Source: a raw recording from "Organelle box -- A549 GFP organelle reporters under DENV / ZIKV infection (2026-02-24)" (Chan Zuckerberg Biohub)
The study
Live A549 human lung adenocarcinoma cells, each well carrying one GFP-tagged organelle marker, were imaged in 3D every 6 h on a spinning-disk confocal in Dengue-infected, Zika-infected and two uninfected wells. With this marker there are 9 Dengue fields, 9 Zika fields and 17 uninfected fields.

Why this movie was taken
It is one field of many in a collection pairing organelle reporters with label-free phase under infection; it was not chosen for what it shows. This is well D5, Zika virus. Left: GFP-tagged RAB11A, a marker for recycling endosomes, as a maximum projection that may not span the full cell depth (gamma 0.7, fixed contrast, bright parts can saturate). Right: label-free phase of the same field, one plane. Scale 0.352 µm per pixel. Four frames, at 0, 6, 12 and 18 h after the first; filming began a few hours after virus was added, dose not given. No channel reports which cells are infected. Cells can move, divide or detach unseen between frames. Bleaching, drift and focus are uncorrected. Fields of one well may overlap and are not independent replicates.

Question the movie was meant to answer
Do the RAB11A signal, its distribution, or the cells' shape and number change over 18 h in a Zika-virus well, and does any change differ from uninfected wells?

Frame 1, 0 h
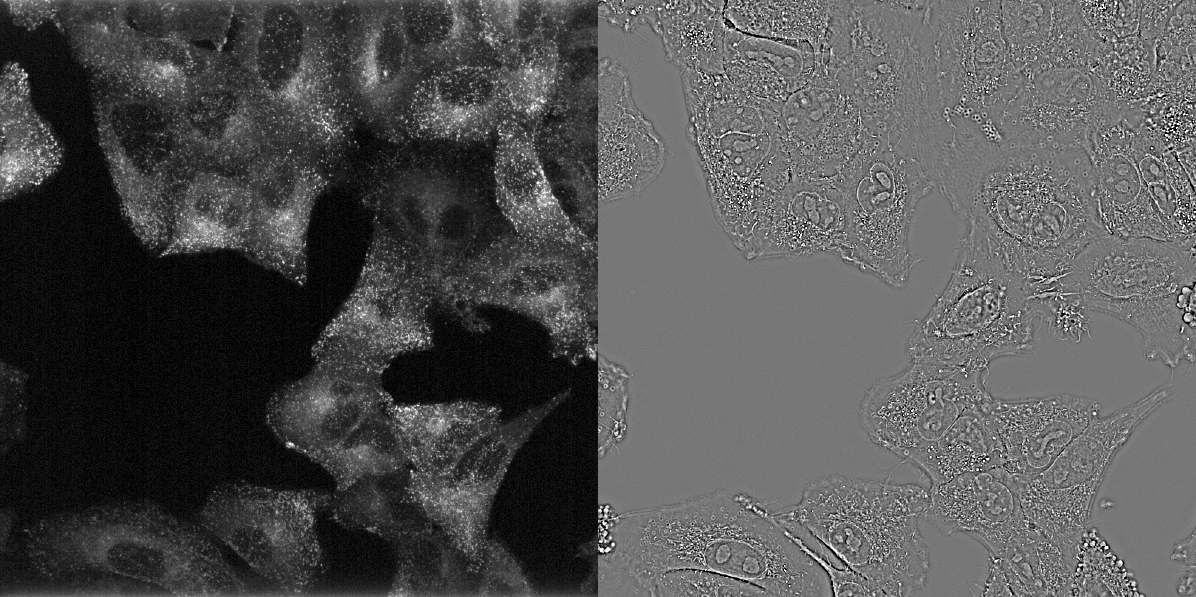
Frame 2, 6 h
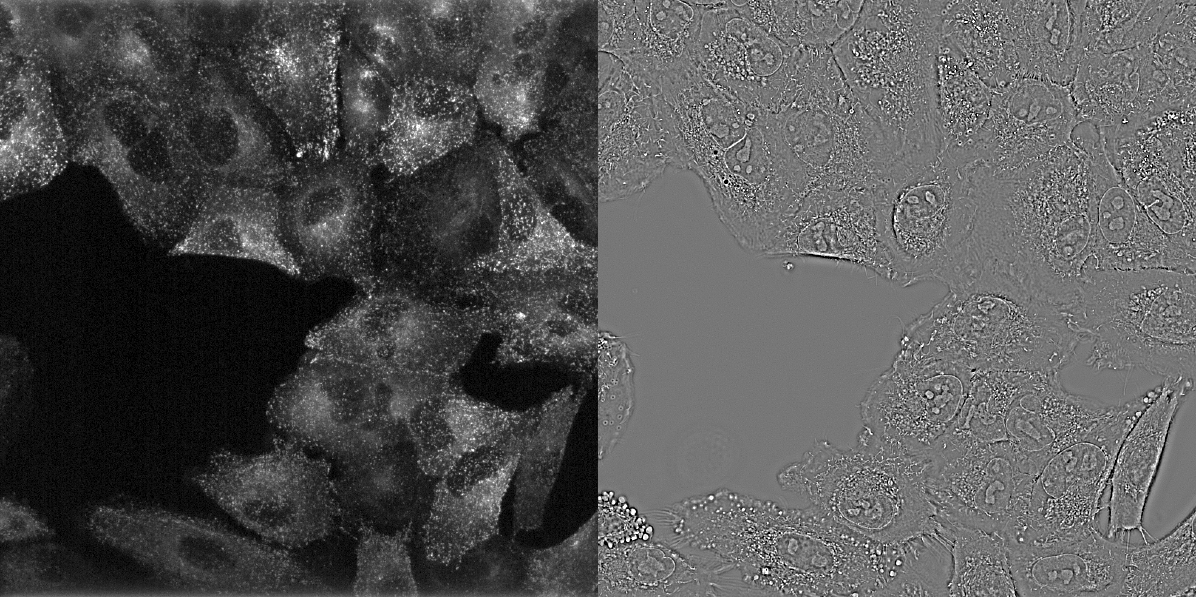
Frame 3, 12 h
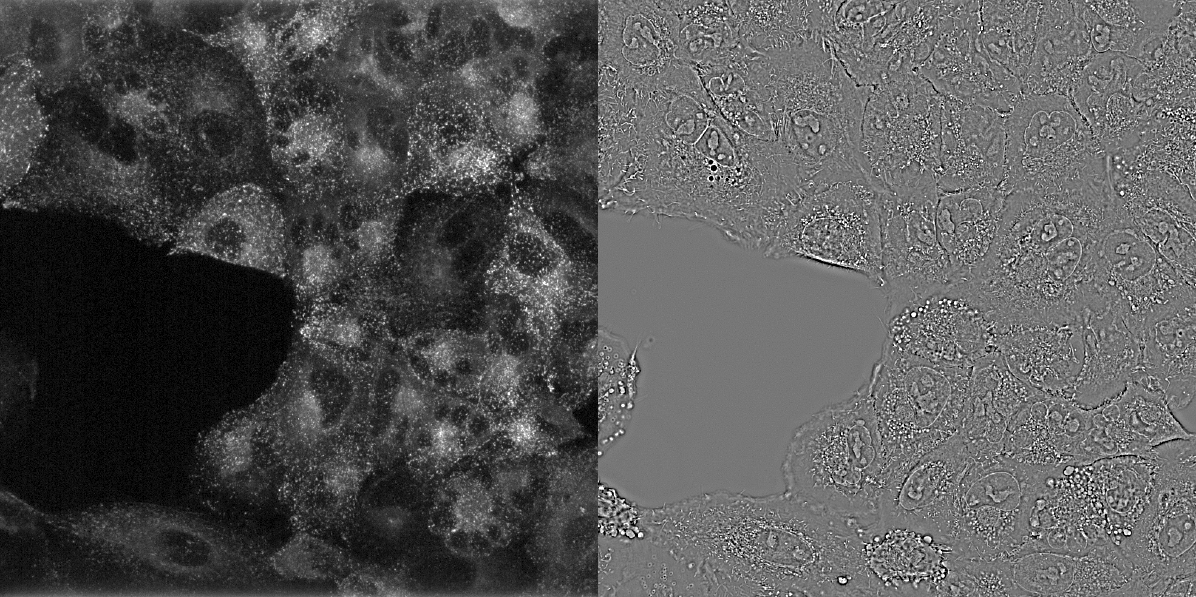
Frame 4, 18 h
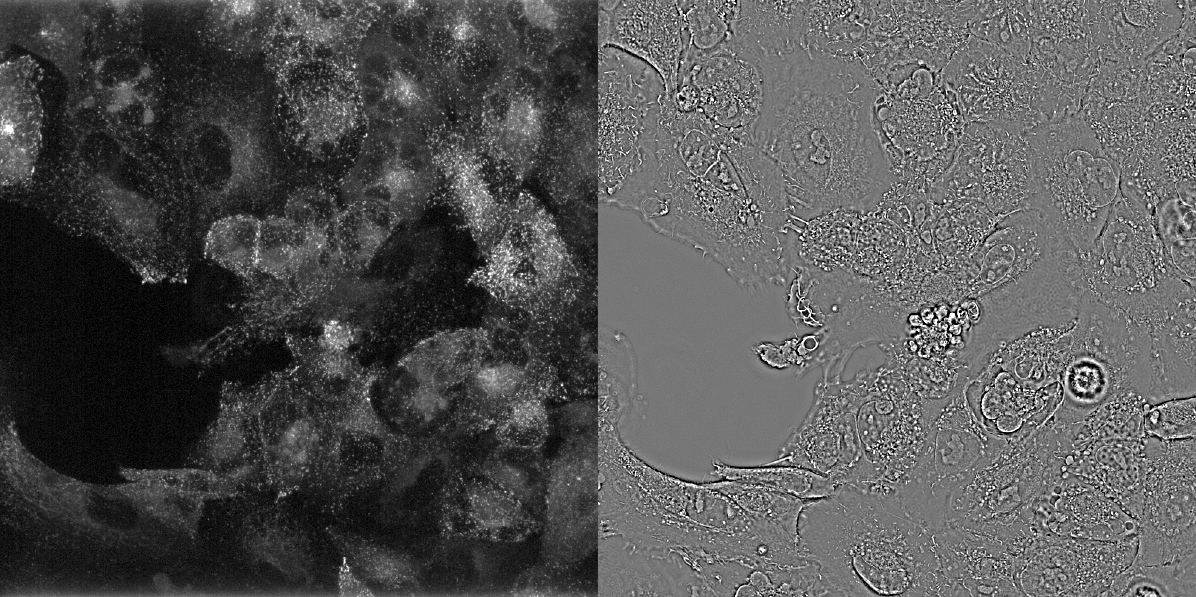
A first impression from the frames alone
The lobulated body may be a late form of the 12 h cells whose RAB11A patch is ringed by voids. Seen: at 12 h several central cells have a hazy RAB11A patch bordered by round voids 5-7 µm wide. At 18 h a lobulated body in the same neighbourhood has RAB11A in a star-shaped centre between RAB11A-poor lobes 7-9 µm wide, so the two share a geometry. Inference: one of the 12 h cells may have contracted while its lobes swelled, so the recycling compartment stayed trapped among nuclear lobes or vacuoles. The notes instead emphasise engulfment or contraction in place. Cell identity across 6 h is not secure, and uninfected cells can also contract.

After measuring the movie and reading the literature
Lobed cells around a central recycling hub
In a Zika-virus well some lung cells have a central clump of recycling-compartment label bordered by dark round areas, and by 18 h four cells in three fields had become lobed bodies, but only one of these four had a clearly ringed cell near its place 6 h earlier, and nothing shows which cells were infected.

The claim that 12 h cells with a void-ringed RAB11A patch become the 18 h lobed body lacks its decisive tests: cells cannot be followed across 6 h, and there is no DNA or infection marker. Where a predecessor could be guessed, 1 of 4 lobed bodies had a clearly ringed one.

RAB11A marks the recycling compartment, normally a cloud near the nucleus. At 12 h several cells here have that cloud bordered by round RAB11A-poor areas; in one, 0.53 against 0.07-0.10. Some voids match phase outlines with nucleolus-like bodies, which suggests lobed or multiple nuclei. At 18 h the focal body has a bright centre (0.24), three dark lobes (0.06-0.07) and a partial gap (0.03 on the left, 0.10 at lower right). The common layout is seen; swelling was not measured.

The focal body's nearest predecessor by place and brightness is the dimmest and least ringed cell, about 7 µm away. A brighter ringed cell lies where the crescent-shaped neighbour sits at 18 h, so engulfment remains possible. A second body, at (322,115), lies near a ringed 12 h cell and fits. Two bodies in ZIKV_5 do not: one had its cloud to one side, and the other's nearest predecessor was not seen as ringed, though the former appears to retract in place. Thus lobed bodies were seen in 2 of 3 Zika fields, 0 of 1 Dengue and 0 of 2 uninfected fields, in an unblinded look at one Zika well.

Void-ringed clouds are not specific to Zika. A detector gave 45/273 late in Zika, 12/89 in Dengue and 4/152 in uninfected fields, but strict settings erased the excess and one put Dengue above Zika. Shuffled tiles did not separate conditions.

The maximum projection could contribute: nuclei of overlapping neighbours can make voids round a cloud, and material above or below can fill a gap. Phase is one plane, so matching outlines need not be at the same depth. Frames 6 h apart could make different cells look like one sequence. The lobed outlines themselves are in single-plane phase and are not made by projection.

The nearest paper opened, PMC8699624, shows Zika and Dengue bending the nucleus beside a centrosome-associated compartment in astrocytoma cells. What is left as new is a RAB11A-centred lobed body in four cells of unknown infection state.

Verdict: geometry seen, precursor link undetermined and weakened by 1 of 4. Retraction of lobed cells is the best account; engulfment, blebbing and a coincidence of normal layout remain. Predicted nucleus and membrane channels with blind counts would test nuclear nature and frequency; frames every few minutes would test lineage.

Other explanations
1. Engulfment / cell-in-cell: for, the focal body lies in a partly dark rim beside a crescent-shaped cell with a folded nucleus. Against, the other 3 of 4 bodies show no obvious crescent host. About 0.25 for the focal body.
2. Plasma-membrane blebs of a dying cell, lobes not nuclear: for, smooth round outlines at the cell edge and a bleb cluster nearby. Against, lobes have little RAB11A and some contain texture. About 0.3; overlaps with contraction and needs a DNA dye.
3. Vacuoles or swollen ER: background knowledge says Zika can vacuolate cells (my search, a check, did not return the primary paper). Against, nucleolus-like bodies in some 12 h voids. About 0.15.
4. Coincidence of layout: the recycling compartment normally sits at the cell centre, so any contracted lobed cell has this geometry, and void-ringed patches occur in uninfected wells (10/118 early, 4/152 late). The 1 of 4 count favours this; about 0.55 as a sufficient account of the proposed link.
5. Projection: neighbours' nuclei over or under a cloud could make a ring of voids in a maximum projection. Not excluded for A; less likely for C, where phase outlines match. About 0.2.
6. Well or crowding effect unrelated to virus: not excluded, one infected well.

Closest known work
Nearest: PMC8699624 (opened at passages). Zika in SNB19 astrocytoma cells: ER condenses into a toroidal viroplasm beside the nucleus, closely associated with centrosome and Golgi; the nucleus is typically distorted to a concave bean shape; mature in 79% of infected cells at 24 h vs 23% at 12 h; similar in DENV-2. Same: nucleus bent beside a central organelle hub at similar times. Differs: other cells, fixed stains with viral markers, bean-shaped not multi-lobed nuclei, no RAB11A or lobed contraction in passages read (one word query appears to have failed). Left as new: only the RAB11A-centred lobed body in 4 cells, of unknown infection state.
PMC13517270 (opened at passages): NS3 alone drives a similar compartment; no RAB11A in passages returned.
PMC5303270 (opened at passages): Zika gives extra centriolar foci and multipolar spindles in HeLa, a possible route to multiple nuclei.
PMC4810254 (opened at passages): review of recycling endosomes in viral infection; not this geometry.
PMC10766649 and PMC8435300: opened at passages, no nuclear lobing or lobed bodies returned. PMC10754076: word query without match, abstract only, ER concentrates in perinuclear compartments.

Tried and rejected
Void-ring detector, five settings, share of patches at 12+18 h: default (>=4 voids) 16.5% Zika, 13.5% Dengue, 2.6% uninfected; without the main movie Zika 12.6%. Loose voids 38.1%, 24.7%, 19.7%. Strict voids (0.45) 1.5%, 0%, 0%; (0.5) 1.1%, 0%, 0%. Strict patches 9.3%, 14.3%, 4.1% (>=4) and 28.8%, 39.3%, 24.5% (>=3), so Dengue exceeds Zika. Default at 0+6 h: Zika 10.0%, Dengue 13.2%, uninfected 8.5%. Single frames vary widely: ZIKV_8 had 1 at 12 h and 9 at 18 h; ZIKV_5 10 then 3. The strict settings also lose rings visible by eye, so their low counts are not evidence of absence.
Shuffled patch tiles: 7 of 84 called ringed: Zika 4/42, Dengue 2/14, uninfected 1/28; no separation.
Shuffled phase tiles: 4 of 126 lobed or gapped, all ZIKV_5 at 18 h; I had already seen the fields and the focal body was not among the tiles, so neither blind nor sensitive.
Phase correlation gave unreliable shifts. Folders other8 and other10 were present without my opening them and were not used.

